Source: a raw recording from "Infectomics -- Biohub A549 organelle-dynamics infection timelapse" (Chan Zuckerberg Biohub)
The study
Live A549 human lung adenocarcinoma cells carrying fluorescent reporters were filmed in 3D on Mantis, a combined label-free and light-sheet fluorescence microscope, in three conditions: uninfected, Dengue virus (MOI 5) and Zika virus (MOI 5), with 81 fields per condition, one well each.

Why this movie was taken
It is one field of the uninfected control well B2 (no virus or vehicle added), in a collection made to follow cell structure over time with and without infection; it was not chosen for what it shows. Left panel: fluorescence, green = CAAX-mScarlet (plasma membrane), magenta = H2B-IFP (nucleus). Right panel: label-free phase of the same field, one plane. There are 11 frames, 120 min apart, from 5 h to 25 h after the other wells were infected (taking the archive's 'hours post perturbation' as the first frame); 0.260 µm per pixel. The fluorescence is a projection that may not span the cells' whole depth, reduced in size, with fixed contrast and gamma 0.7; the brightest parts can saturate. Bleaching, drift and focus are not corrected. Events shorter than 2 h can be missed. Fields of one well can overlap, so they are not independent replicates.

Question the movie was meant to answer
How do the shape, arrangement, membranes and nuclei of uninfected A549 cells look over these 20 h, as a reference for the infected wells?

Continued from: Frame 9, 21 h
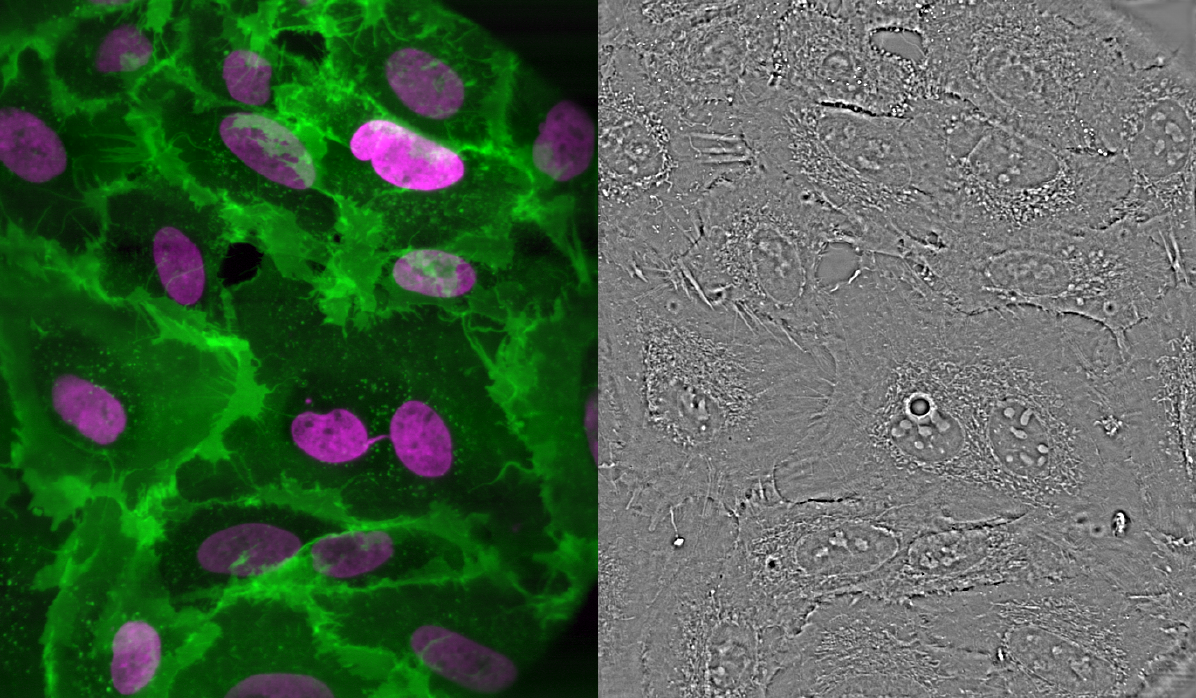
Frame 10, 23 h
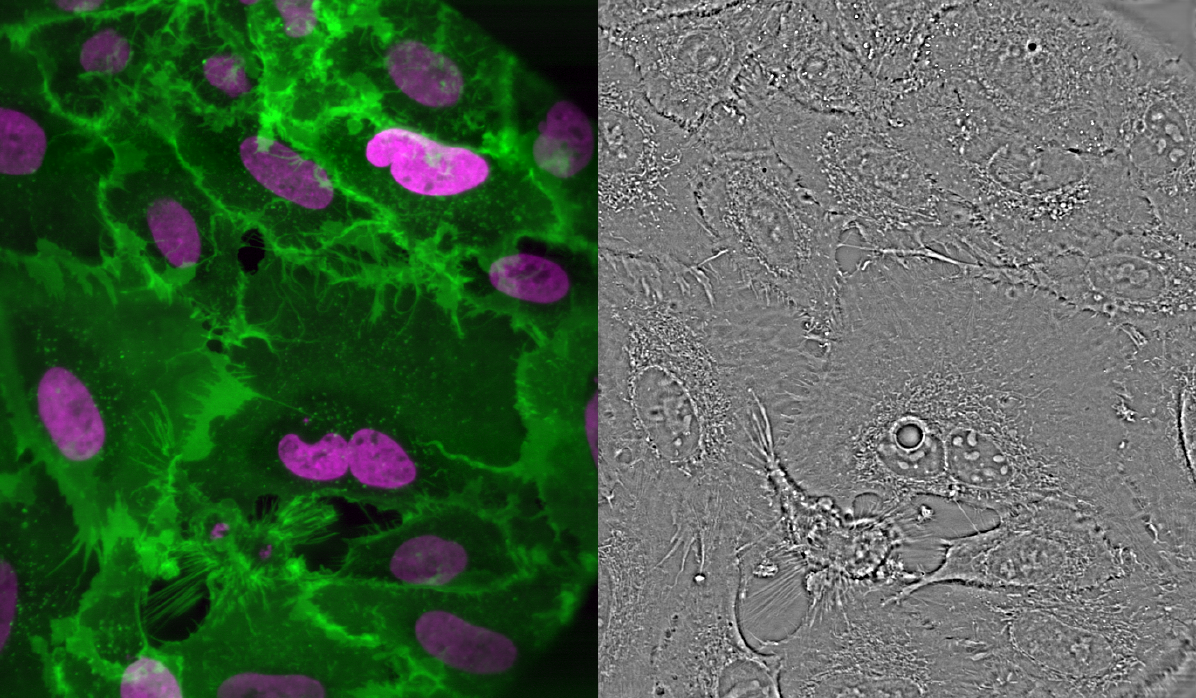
A cell below the binucleate one has rounded up and let go of much of its substrate: its oval nucleus is gone, replaced by two small, compact H2B masses. Dense CAAX-positive retraction fibres radiate across newly bared substrate, and its neighbour's nucleus has shifted away. This resembles the 5 h pair that later respread, in the spacing and texture of the masses as well as the fibres, so late mitosis is the likelier reading, with the projection catching only part of the chromatin. The masses are locally brighter than the neighbouring nucleus, as condensed chromatin should be. However, phase shows a rough, bubbly body, so apoptosis with nuclear fragmentation is not excluded. Respreading with two intact nuclei would decide it.

The binucleate cell's nuclei now press together, and no separate H2B bridge is visible; it may have been absorbed or be hidden in the contact. The vacuole-like body, now about 6 µm wide, sits in a deeper, cup-shaped notch in one nucleus, strengthening the case that it deforms the envelope. The speck remains separate.

The migrating first daughter has travelled about 25 µm farther toward the outer margin, while spreading membrane leaves only small gaps behind it.

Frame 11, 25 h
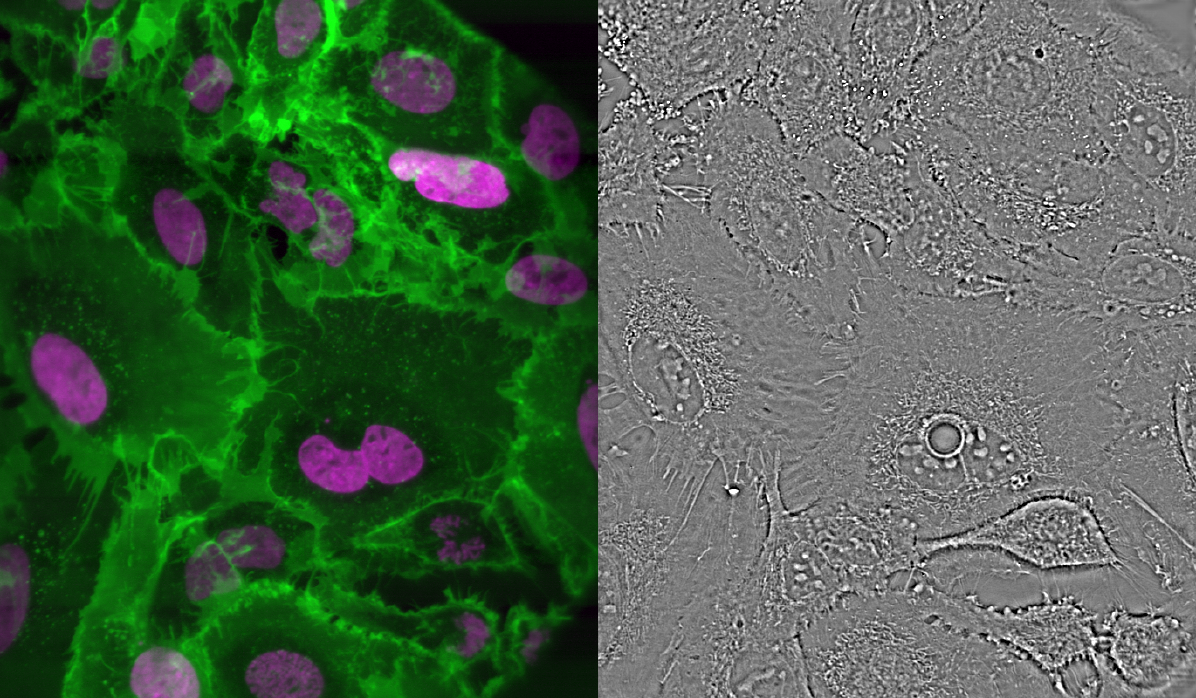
Several cells in this sheet are dividing or have just divided. The cell below the binucleate one was dividing: instead of fragmenting, it has respread with two larger, adjacent nuclei, and phase shows nucleoli. That favours mitosis over the apoptosis left open at 23 h.

Near the lower margin, an oval nucleus has been replaced by two irregular H2B masses without nucleoli, in two thick cells joined by a narrow neck beside bared substrate. These are almost certainly sisters in late mitosis rather than incoming neighbours. Between these sites, the compact neighbour has drawn in to a teardrop shape, and its H2B has resolved into clustered, arm-like chromosomes with no nuclear outline. It is very probably in mitosis before anaphase, although it has not yet rounded fully. Near the bright, cleft cell, one long oval nucleus has given way to two lobed nuclei of matching H2B brightness, probably recently reassembled after another division. A coarsely speckled nucleus at the lower edge may be condensing.

The binucleate cell persists, its nuclei closely pressed around the vacuole-like body, now about 8 µm wide, and the speck still separate. This uninfected baseline therefore includes rounding, retraction, gaps and nuclear defects, so none alone identifies infection.

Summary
These uninfected A549 cells keep a crowded sheet together while they migrate and divide. Adhesion and spreading lamellae cover substrate, whereas contraction, migration and mitotic rounding expose it. The round pair at 5 h respread as two interphase daughters by 7 h, closing most of their gap. They later pulled apart, with bare substrate opening between them at 13–17 h, and one migrated away from 19 h.

A second division, probably between 5 and 7 h, left sisters joined by an H2B chromatin bridge, fine at 9 h and clear at 11 h. The bridge survived changes in course and length through 19 h. By 21 h the sisters had probably merged into a binucleate cell, most likely because abscission was never completed. Their nuclei were pressed together by 23 h and stayed so at 25 h.

A large cell divided between 13 and 15 h, baring a patch that its respreading daughters largely resealed by 17 h; a fainter H2B bridge joined them too. Another cell near the upper edge probably divided in the same interval. The bright, cleft cell drew in by 17 h and smoothed by 19 h, while a neighbour took over much of the ground it had left. A cell that rounded at 23 h had become a respread pair of nuclei by 25 h, when two further sites were almost certainly in mitosis and one more pair had probably just formed. No death was clearly seen.

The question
The movie answers it partly. Uninfected cells are mostly broad and flat, with oval nuclei, visible nucleoli, perinuclear granules and CAAX-rich, spiky borders (5, 11, 21 h). Their arrangement keeps changing: gaps open and close (5, 15, 21 h), and dividing cells round up and respread (5–7, 13–17 and 23–25 h). Cleft nuclei, chromatin bridges (11, 15, 17 h), a probable binucleate cell (21, 25 h) and a vacuole-like body (15–25 h) also occur without virus.

One field cannot give their frequencies. The 2 h interval hides most mitoses, the projection may miss membrane or chromatin, and later crowding may reflect culture time. Infection effects need comparison across wells.

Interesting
1. Bridged sisters apparently became one cell about 12–16 h after division, and a second division in the field also left a bridge. Regressed cytokinesis could make this line's tetraploid cells. Both bridges are near certain; the merger is probable. Film every few minutes with midbody, Aurora B and lamin markers, test whether photobleaching CAAX or a cytosolic dye on one side depletes the other, and check whether reporter expression or light dose raises bridge frequency.

2. The vacuole-like body grew steadily, from about 1.5 µm at 15 h to 4 µm at 21 h and 8 µm at 25 h, as the nucleus beside it became notched and then cupped; a dark spot at 13 h may be its precursor. It could be a swollen endosome, a macropinosome or an engulfed remnant. Enlargement is certain, identity unknown. Growth began before the merger, so the merger did not start it. Try dextran, LAMP1 and lipid dyes, and PIKfyve inhibition in sibling wells, with lamin imaging for nuclear deformation.

3. The cell with the brightest H2B kept a cleft nucleus from 5 to 25 h without visibly dividing, even while its edge drew in. It may be polyploid or arrested, or simply express more reporter; confidence is low. DNA content, EdU, p21 and lamin staining would distinguish these.

